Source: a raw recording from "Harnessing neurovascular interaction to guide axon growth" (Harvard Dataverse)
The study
The authors grow small vessels from human brain endothelial cells (hCMEC/D3, unlabelled) and GFP-labelled human brain vascular pericytes in a collagen/hyaluronan hydrogel inside a microfluidic device, for use in spinal cord repair. This assay tests the vessels' barrier; no neurons or axons are described in it.

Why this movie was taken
It is one of many barrier-assay recordings, made at several stage positions per device, with or without 10 U/mL thrombin. Here the file name says static (read as grown without flow) and names no thrombin; day 5 according to the paper. 4-kDa FITC-dextran is perfused through the gel, outside the vessels (cells and dye are inferred from the paper). Grey is 488 nm fluorescence: GFP (bright cells) and dextran (diffuse) share one channel, and anything that excludes dye looks dark. Single confocal plane, 59 frames 61.1 s apart, 0 to 59.0 min; 0.82 µm/pixel. Time 0 is frame 1; perfusion onset and pump rate are unrecorded. Smoothed and shrunk to 768 px, fixed contrast, gamma 0.7. Not registered: gel or focus drift can move cells or take them out of the plane. Abrupt view changes and horizontal seams are artefacts. The field need not contain a vessel lumen.

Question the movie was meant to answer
How does dextran fluorescence change over time inside vessel lumens, if any are present, compared with the surrounding gel?

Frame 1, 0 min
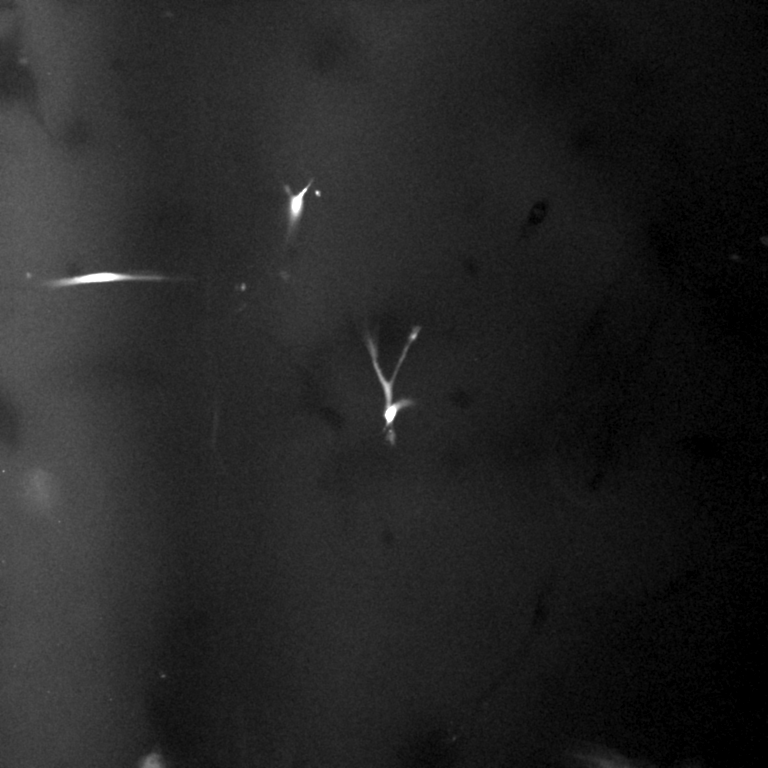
The system is a small piece of engineered brain microvasculature: unlabelled endothelial cells and GFP-expressing pericytes in a collagen/hyaluronan gel. In brain vessels generally, endothelial tight junctions restrict solute passage between cells, and pericytes on the outer wall help stabilise that barrier. The assay tests it from outside in: 4-kDa dextran, small enough to move readily through hydrated gel, bathes the tissue, so a sealed lumen should stay darker than the gel around it while a leaky one fills.

At time 0 dextran has apparently already entered but has not equilibrated. The gel is brightest around and beyond the spindle-shaped pericyte and nearly black on the opposite side, as expected if dye arrives from that pericyte's side. The fall is not smooth: a straight darker band already lies between the spindle-shaped pericyte and mid-field, so shading or uneven illumination contributes too. Three pericytes are clear: one stretched over roughly 120 µm, one compact with short processes, and one with a forked process, probably gripping matrix fibres. They lie apart and line no visible tube.

Small dark patches are probably unlabelled endothelial cells excluding dye. One, about 20 µm long, has a slightly brighter interior, which could be a cell body, a vacuole or a tiny lumen. No continuous lumen is evident, so this field may report mainly dye spread through gel around scattered cells.

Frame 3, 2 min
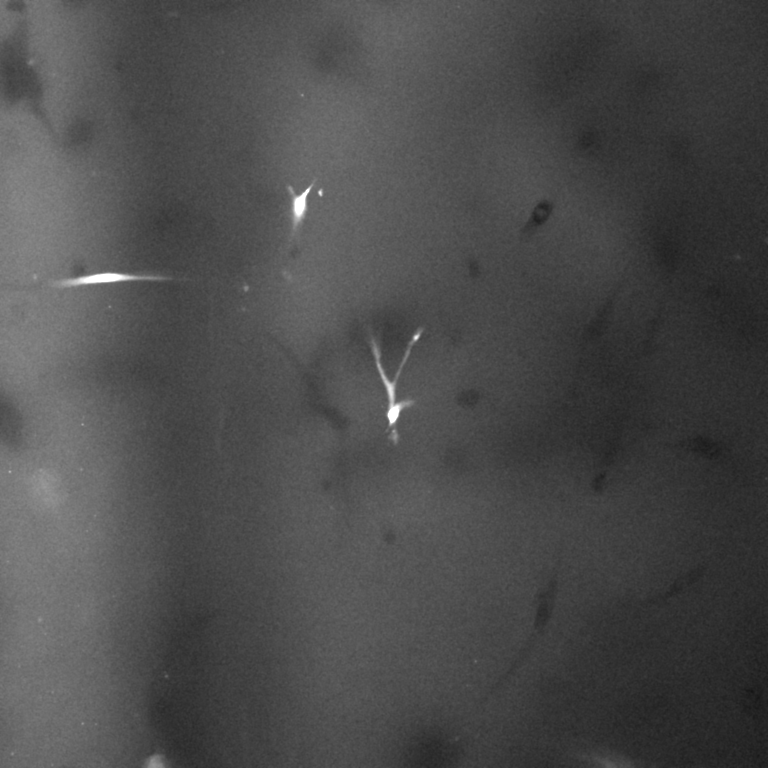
Dextran is still flooding the gel. The gel brightens at each minute, and its far side goes from nearly black to mid-grey. Diffusion alone would take roughly 25 min to cross a field this wide: 4-kDa FITC-dextran has a diffusion coefficient near 135 µm²/s in solution and diffuses slightly more slowly in dilute collagen [PMC3842966]. Interstitial flow, or dye arriving from above and below this plane, therefore likely contributes.

The tissue itself moves as the dye rushes in. During the first minute the cells shift together away from the dye-rich side, most by about 2–3 µm but the spindle-shaped pericyte by about 4 µm, and they then stay displaced. A push of perfusion fluid straining the soft gel could do this, and the unequal shifts hint at strain, though stage movement or a slight focus change is possible.

The rising dye outlines the cells that exclude it. Several have slender bodies with long, thin processes, as expected of cells spread along matrix, and their exclusion of dextran suggests intact membranes. They are probably endothelial, though pericytes with little GFP are possible. They look solitary, and none encloses a clear lumen. The ring-shaped one keeps its dark rim and paler centre, but out-of-focus dye could explain that. The pericytes keep their shapes, and the darker band persists.

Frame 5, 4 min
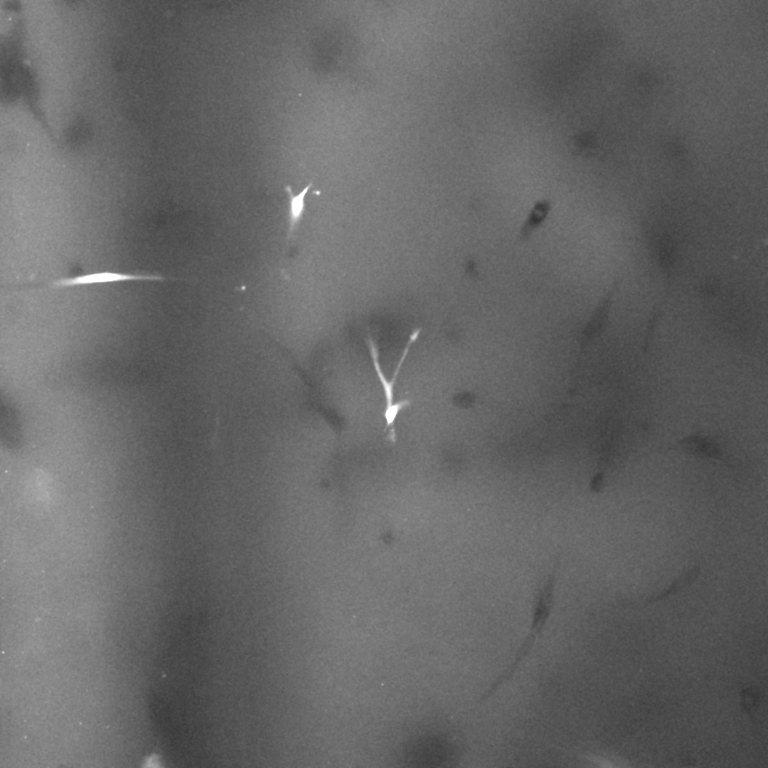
Dextran loading is still fast but brakes sharply by 4 min. Between 3 and 4 min the bright side gains only about a third as much as in the minute before, and the far side little more than half. The gradient has flattened yet remains steep, with the far side under half as bright as the bright side, so the extracellular space is not near equilibrium.

As loading slows, the cells shift back together by about 1.5–3 µm toward the dye-rich side, again with the spindle-shaped pericyte moving most. They had been pushed the other way in the first minute, so the displacement brackets the fastest filling. A transient pressure-driven flow that strained the gel and then relaxed would explain both; a stage movement happening at the same times cannot be excluded. Because the cells move as a group, this is not migration.

The dark band between the spindle-shaped pericyte and mid-field brightens too but stays dimmer than both flanks. A sealed lumen could lag like this, yet the band is straight, spans the field and shows no resolvable endothelial wall, so shadowing or out-of-plane material remains likelier.

The unlabelled cells still exclude dye, so their outlines sharpen as the gel brightens. One slender cell's trailing process now reads for roughly 100 µm; cells cannot extend that far in two minutes, so contrast has revealed it. A second ring-shaped outline emerges near the far edge, again too small to call a lumen. The pericytes keep their shapes.

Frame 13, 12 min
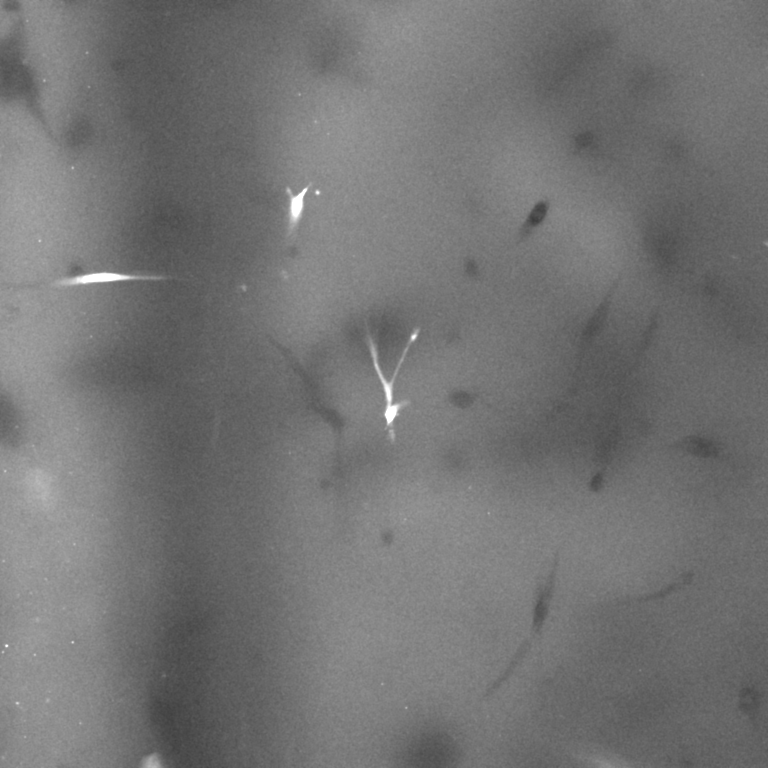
Dextran loading pauses and then resumes at a slower pace. Until about 8 min the gel around the spindle-shaped pericyte gains nothing while the far side keeps brightening; after that the whole field rises again. By 12 min the far side is nearly half as bright again as at 4 min and the dye-rich side only about a tenth brighter, so the gradient is shrinking but no plateau has been reached. Flow probably carried much of the early surge, and this slower evening-out suits diffusion, perhaps with a still rising supply.

The dark band brightens in proportion to the dye-rich side, holding about half its brightness. Dextran of 4 kDa should diffuse across about 100 µm of open gel within a few minutes, so a lag in filling is now a poor explanation, and constant-ratio dimming is what a shadow would give. Dye-excluding material above or below the plane is also possible.

The ring-shaped cell has lost most of its pale centre and now looks almost uniformly dark. A leaky lumen should have stayed bright, so the ring was probably a vacuole or a different optical slice of a solid cell.

Another unlabelled cell thins to a curved process ending in a knob. Over these minutes the knob creeps a few micrometres toward the rest of the cell, while the slender cell beside it stays put; that could be the start of retraction, or a tilted process passing through focus. The unlabelled cells still exclude dye, and the pericytes stay in place.

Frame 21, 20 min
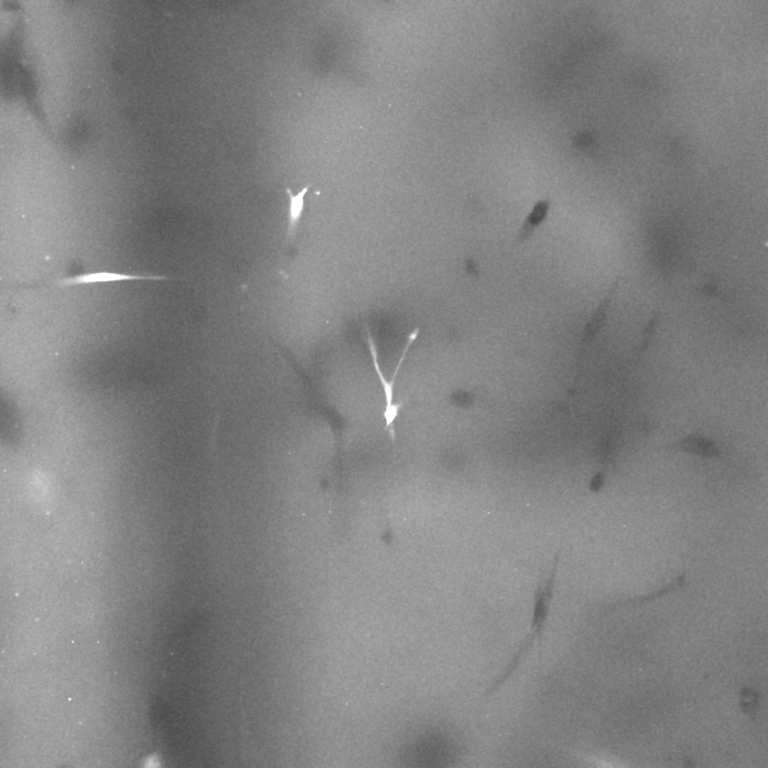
Dextran keeps loading the gel at a steady pace. Over these eight minutes the far side gains about 30% and the dye-rich side about 15%, so the extracellular space is still filling and the gradient is still flattening. The unequal gains argue against a simple change in detector gain. The dark band rises in step with the dye-rich side, which supports shadowing over delayed filling.

One unlabelled cell is moving. The knobbed end of its curved process travels about 6 µm toward the cell's middle, while the slender cell beside it stays within about a micrometre. Shared drift cannot explain that. The steady, one-way course favours retraction, probably actomyosin pulling in a process whose tip has let go of the matrix, though a tilted process moving slowly through focus could look similar. The forked pericyte's short side process also fades, from retraction or focus.

The ring-shaped outline near the far edge keeps a brighter centre, but it could be a vacuole or an optical slice; no dextran-filled lumen is established. A few bright particles, probably dextran aggregates or debris, are collecting on the dye-rich side. The unlabelled cells still exclude dye.

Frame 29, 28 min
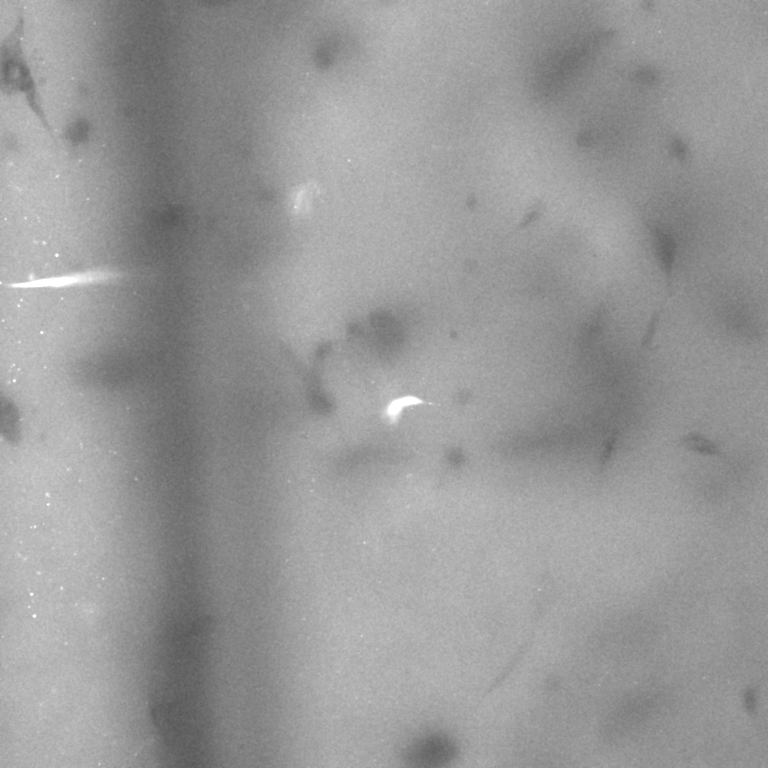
Dextran is still accumulating in the gel: by 26 min the far side has gained another 15% and the dye-rich side about 7%, a little slower than before. The curved process keeps shortening. Its knob moves a further 6–7 µm toward the cell's middle by 26 min, at about 1 µm/min and somewhat faster than earlier, and it now almost touches the body. Neighbouring cells hold still, so sustained retraction is the best reading, although no marker reports force or adhesion.

Between 26 and 28 min cells across the whole field blur, vanish or sharpen together, so the focal plane has moved through the gel. The forked pericyte has not withdrawn its two arms and grown a hooked one in two minutes: at 27 min both appear together, as expected of one branched cell, or possibly two touching cells, spanning depths. The spindle-shaped pericyte likewise runs obliquely through the gel. The retracting cell leaves focus, so its fate is unknown.

This slice brings an unlabelled cell at the margin of the dye-rich side into focus, with tapering processes and a paler spot in its body, perhaps a vacuole; no connected lumen appears. The ring near the far edge now looks solid. The dark band sharpens and narrows into a straight stripe with an angular step along it, favouring an out-of-plane object or its shadow over a vessel. The jump in gel brightness at 26–28 min cannot be read as new dye entry, because the depth changed.

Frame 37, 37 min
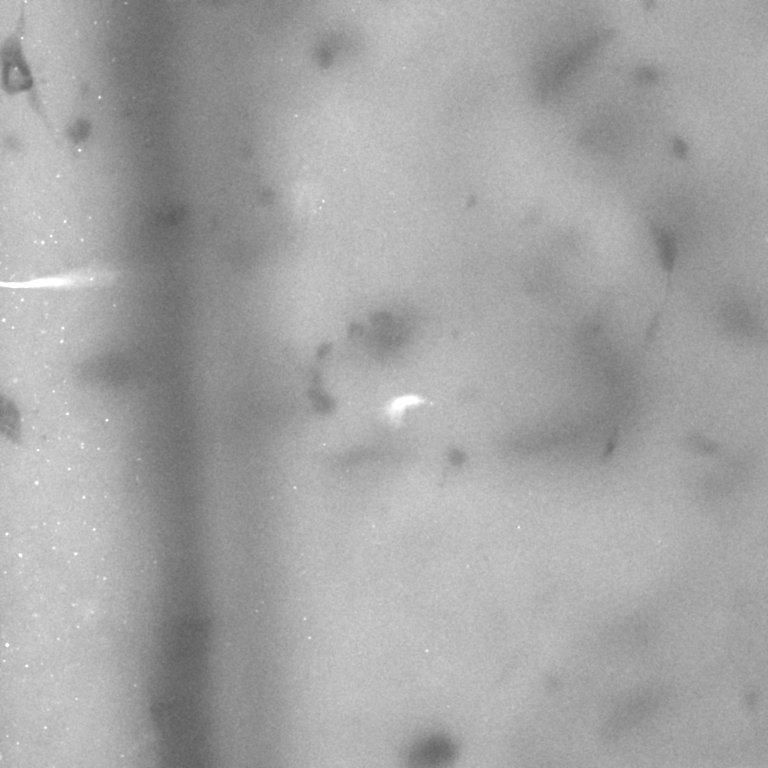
Extracellular dextran is still rising: over nine minutes the far side brightens by about 15% and the dye-rich side by about 9%. The imaged plane is also still drifting in depth, so part of that gain could be optical, but the far side's larger rise continues the slow flattening of the gradient. The hooked pericyte softens, the compact pericyte's blurred remnant fades, and the slender cell's process vanishes, so this is not coordinated retraction. The spindle-shaped pericyte's sharpest part shifts about 4 µm along its axis, supporting its oblique course.

The unlabelled cell at the margin of the dye-rich side now shows a closed dark rim, complete from about 33 min, around a pale centre. The centre is clearly brighter than the rim but reaches only about 70% of nearby gel. Endothelial cells form pinocytic vacuoles that fuse to make lumens [PMC7307772], but this could also be a fold around gel or a changed optical slice; one cell does not establish a vessel.

Tiny bright particles become more numerous on the spindle-shaped pericyte's side, probably dextran aggregates or debris carried by flow and caught in matrix, although the changing plane could also reveal them. The dark band persists without a visible endothelial wall, so barrier function remains untested here.

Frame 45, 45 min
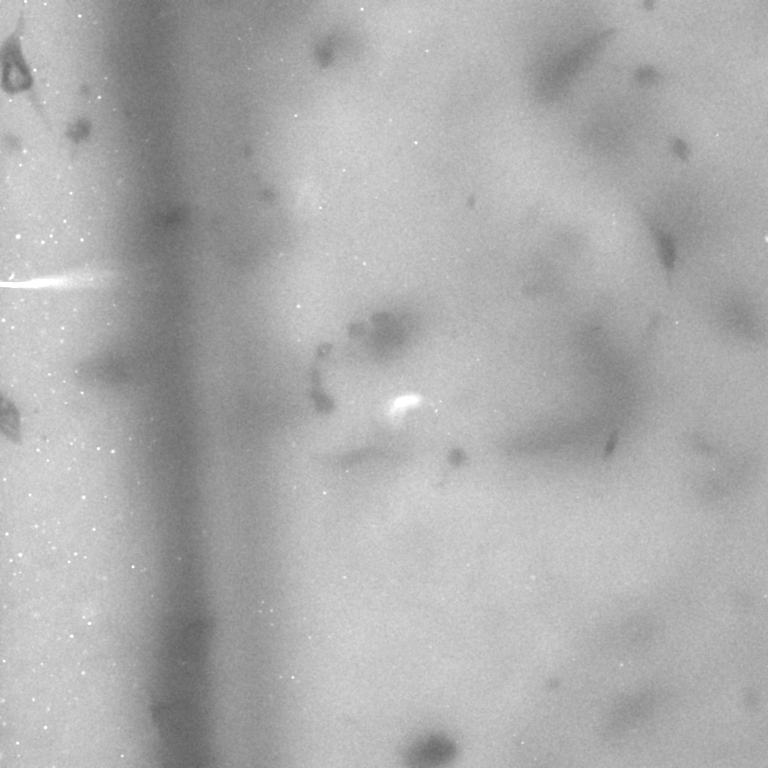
Dextran loading is slowing but not finished: over eight minutes the far side gains about 10% and the dye-rich side about 4%. The spindle-shaped pericyte, whose oblique body reveals focus change, now shifts only about half a micrometre, so much of this rise is probably new dye. The dark band keeps its position and brightens with the dye-rich flank, with no endothelial wall resolved.

The hooked pericyte loses its fine tip and looks more compact by 45 min. Retraction is possible, but one unlabelled cell's tail fades while an obliquely lying cell sharpens, so a slightly changing optical slice explains all three better; rising dextran also hides faint GFP. The unlabelled cell at the margin of the dye-rich side keeps its closed rim and pale centre. That persistence makes a momentary focus effect less likely, but cannot separate a vacuole from a fold around gel. Its centre holds about 70% of the gel's brightness, so dye is not visibly filling it relative to the gel.

Many bright particles near the spindle-shaped pericyte hold fixed positions, so they are probably lodged in matrix, while others appear or vanish between minutes, including beyond the band, where they are becoming commoner. Those may be suspended in moving fluid, though no flow direction can be followed. Barrier function is still untested here.

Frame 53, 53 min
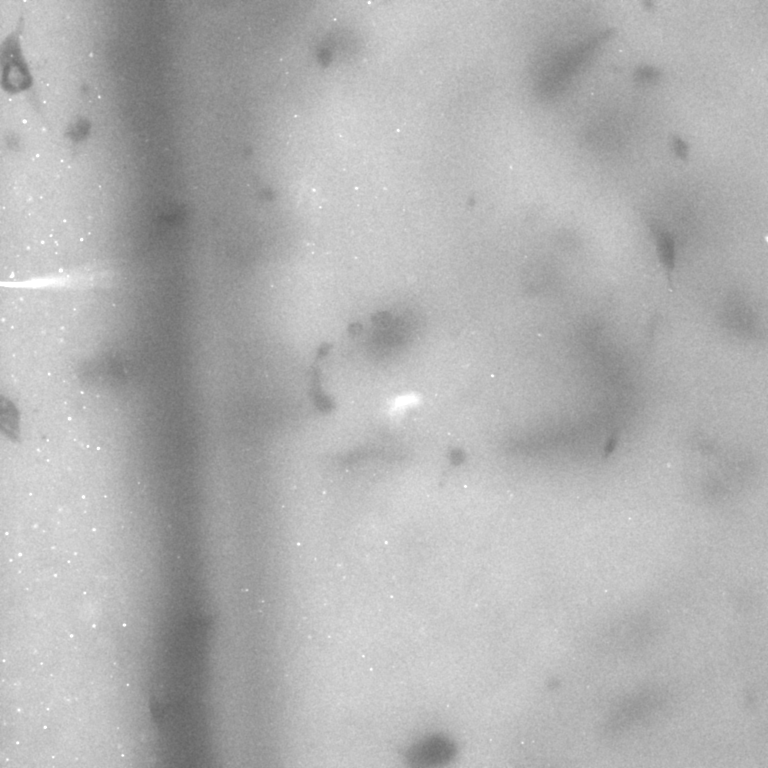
Dextran is approaching saturation in the gel: over these eight minutes the dye-rich side gains only about 3% and the far side about 5%, and the far side now reaches some 85% of the dye-rich side. The dark band still holds about half the brightness of the dye-rich flank. It has brightened with the gel rather than staying dark or catching up. A steady proportion fits shadowing better than either a sealed space or slow entry.

The cells stay put, moving less than about 1 µm. The hooked pericyte barely changes, so the shortening seen before 45 min does not continue as retraction. The curved cell and the small rimmed body near it also keep their forms. Cells this still over eight minutes, in continuing dye, give no sign of contraction or rounding.

The unlabelled cell at the margin of the dye-rich side still has its closed rim and pale centre, at an unchanged fraction of gel brightness. Endothelial vacuoles can take up extracellular fluid by pinocytosis, so dye inside one is possible, but gel glow from above and below would look the same. Bright particles keep collecting beyond the band, which suggests slow transport through the gel. No lumen offers a barrier test.

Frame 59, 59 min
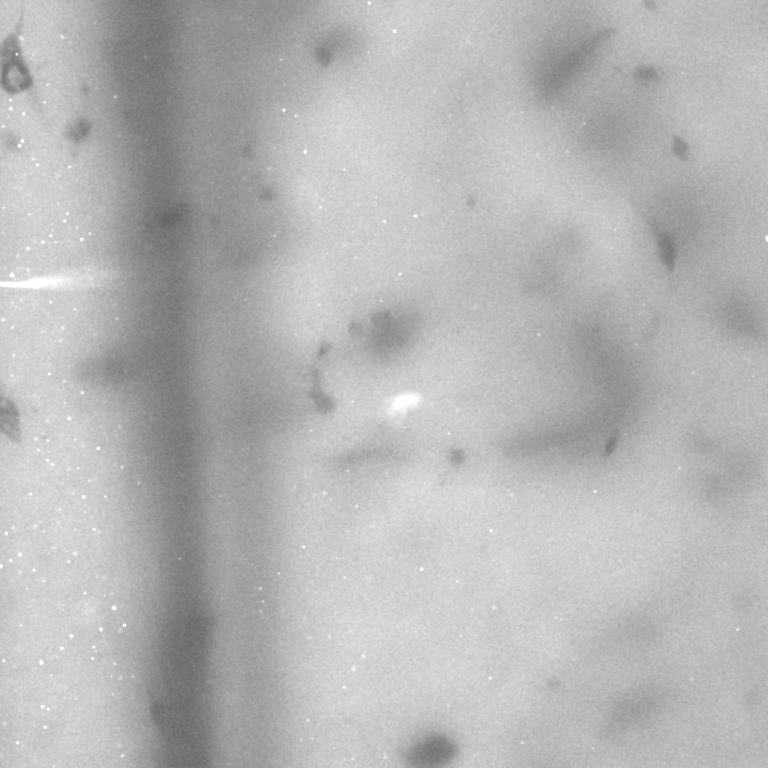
Dextran is still creeping upward at the end: the extracellular space gains about 3% on the dye-rich side and 4% on the far side over these six minutes, so loading has slowed greatly without strictly reaching a plateau. The dark band keeps its proportion to the dye-rich flank and shows no endothelial wall.

The cells stay in place, within about half a micrometre. The slender cell toward the far side still has its fine tail, the small rimmed body keeps its rim, and the curved cell's ends do not draw together. The unlabelled cell at the margin of the dye-rich side keeps its closed rim and pale centre, still unresolved between a vacuole and a fold around gel.

Over the hour, the gel loaded in two phases: a surge in the first four minutes, too fast across this width for diffusion alone, then a slow rise lasting the rest of the recording while the far side caught up. Unlabelled cells kept excluding dye. That suggests intact plasma membranes, but says nothing about tight junctions. Without an identifiable lumen, this field reports tracer transport through gel and leaves the vessel barrier untested.

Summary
This engineered tissue holds unlabelled cells, probably endothelial, and GFP-labelled pericytes in a hydrated gel. Dextran moves through the gel's pores but is kept out of intact cells. At 0 min dye had only partly entered. By 4 min a surge had filled much of the extracellular space and outlined the dye-excluding cells, although the far side was under half as bright as the dye-rich side. Loading paused on the dye-rich side until about 8 min, then continued steadily, slowed after about 35 min, and was still creeping up at 59 min. By then the far side reached about 86% of the dye-rich side. The early surge probably needed interstitial flow or entry from other depths; the slow phase suits diffusion and a rising supply. The cells were displaced 2–4 µm away from the dye-rich side in the first minute and moved back by 4 min, as a transient push of fluid on the gel might do, though stage movement could too.

Most cells stayed in place. The exception was one unlabelled cell whose curved process shortened progressively from about 5 to 26 min. At 26–28 min the focal plane shifted, replacing the forked pericyte's arms with a hooked form; gel brightness cannot be compared strictly across that change. Later apparent shortening is better explained by depth. Bright particles, probably dextran aggregates or debris, collected on the dye-rich side from about 8 min, became conspicuous after 28 min and later appeared beyond the dark band.

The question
The movie does not answer the lumen part; it answers the gel part. The surrounding gel brightens strongly between 0 and 4 min, then keeps rising: from 4 to 59 min the dye-rich side gains roughly 80% and the far side more than triples, part of it at the 28 min focus change. No continuous endothelial wall enclosing a lumen can be identified, so there is no inside-to-outside comparison. The dark band brightens too, holding about half the brightness of its dye-rich flank from 4 to 59 min. A sealed vessel should not keep pace like this and a leaky one should catch up, so shadowing by an out-of-plane object is likelier; after 28 min the band is a sharper, straight stripe with an angular step. The pale centre of the cell at the dye-rich margin stays near 70% of gel brightness from 37 to 59 min and is not an established lumen. Neither tight barrier nor leak can be claimed.

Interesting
1. The curved process of one unlabelled cell draws its knobbed end in by about 15 µm from 5 to 26 min, at roughly 0.7 µm/min and faster toward the end, beside a cell that stays still. Retraction is likely (moderate confidence); a tilted process in drifting focus is the alternative. A z-stack series with an actin marker and a myosin inhibitor would test it.

2. The unlabelled cell at the dye-rich margin keeps a closed rim around a pale centre from about 33 to 59 min. It could be an early endothelial vacuole, or a fold around gel. Confidence is low. A z-stack with a membrane stain and a washout of the dextran would separate an enclosed space from open gel.

3. The forked pericyte's arms end beside a lobed, dye-excluding body (4 min), which sharpens after the focus shift (28 min). The pericyte may be contacting an endothelial cluster. Their overlap in projection is fairly clear, but contact is uncertain because they focus at different depths. CD31 and N-cadherin staining in 3D would test it.

4. A broad, curved dark shape persists toward the far side at 28–59 min. It could be an out-of-focus multicellular cord, perhaps an immature vessel, or merely neighbouring cells and shadow. Confidence is low. A z-stack with CD31 and ZO-1 would show whether cells join around a lumen; dextran could then test its barrier.

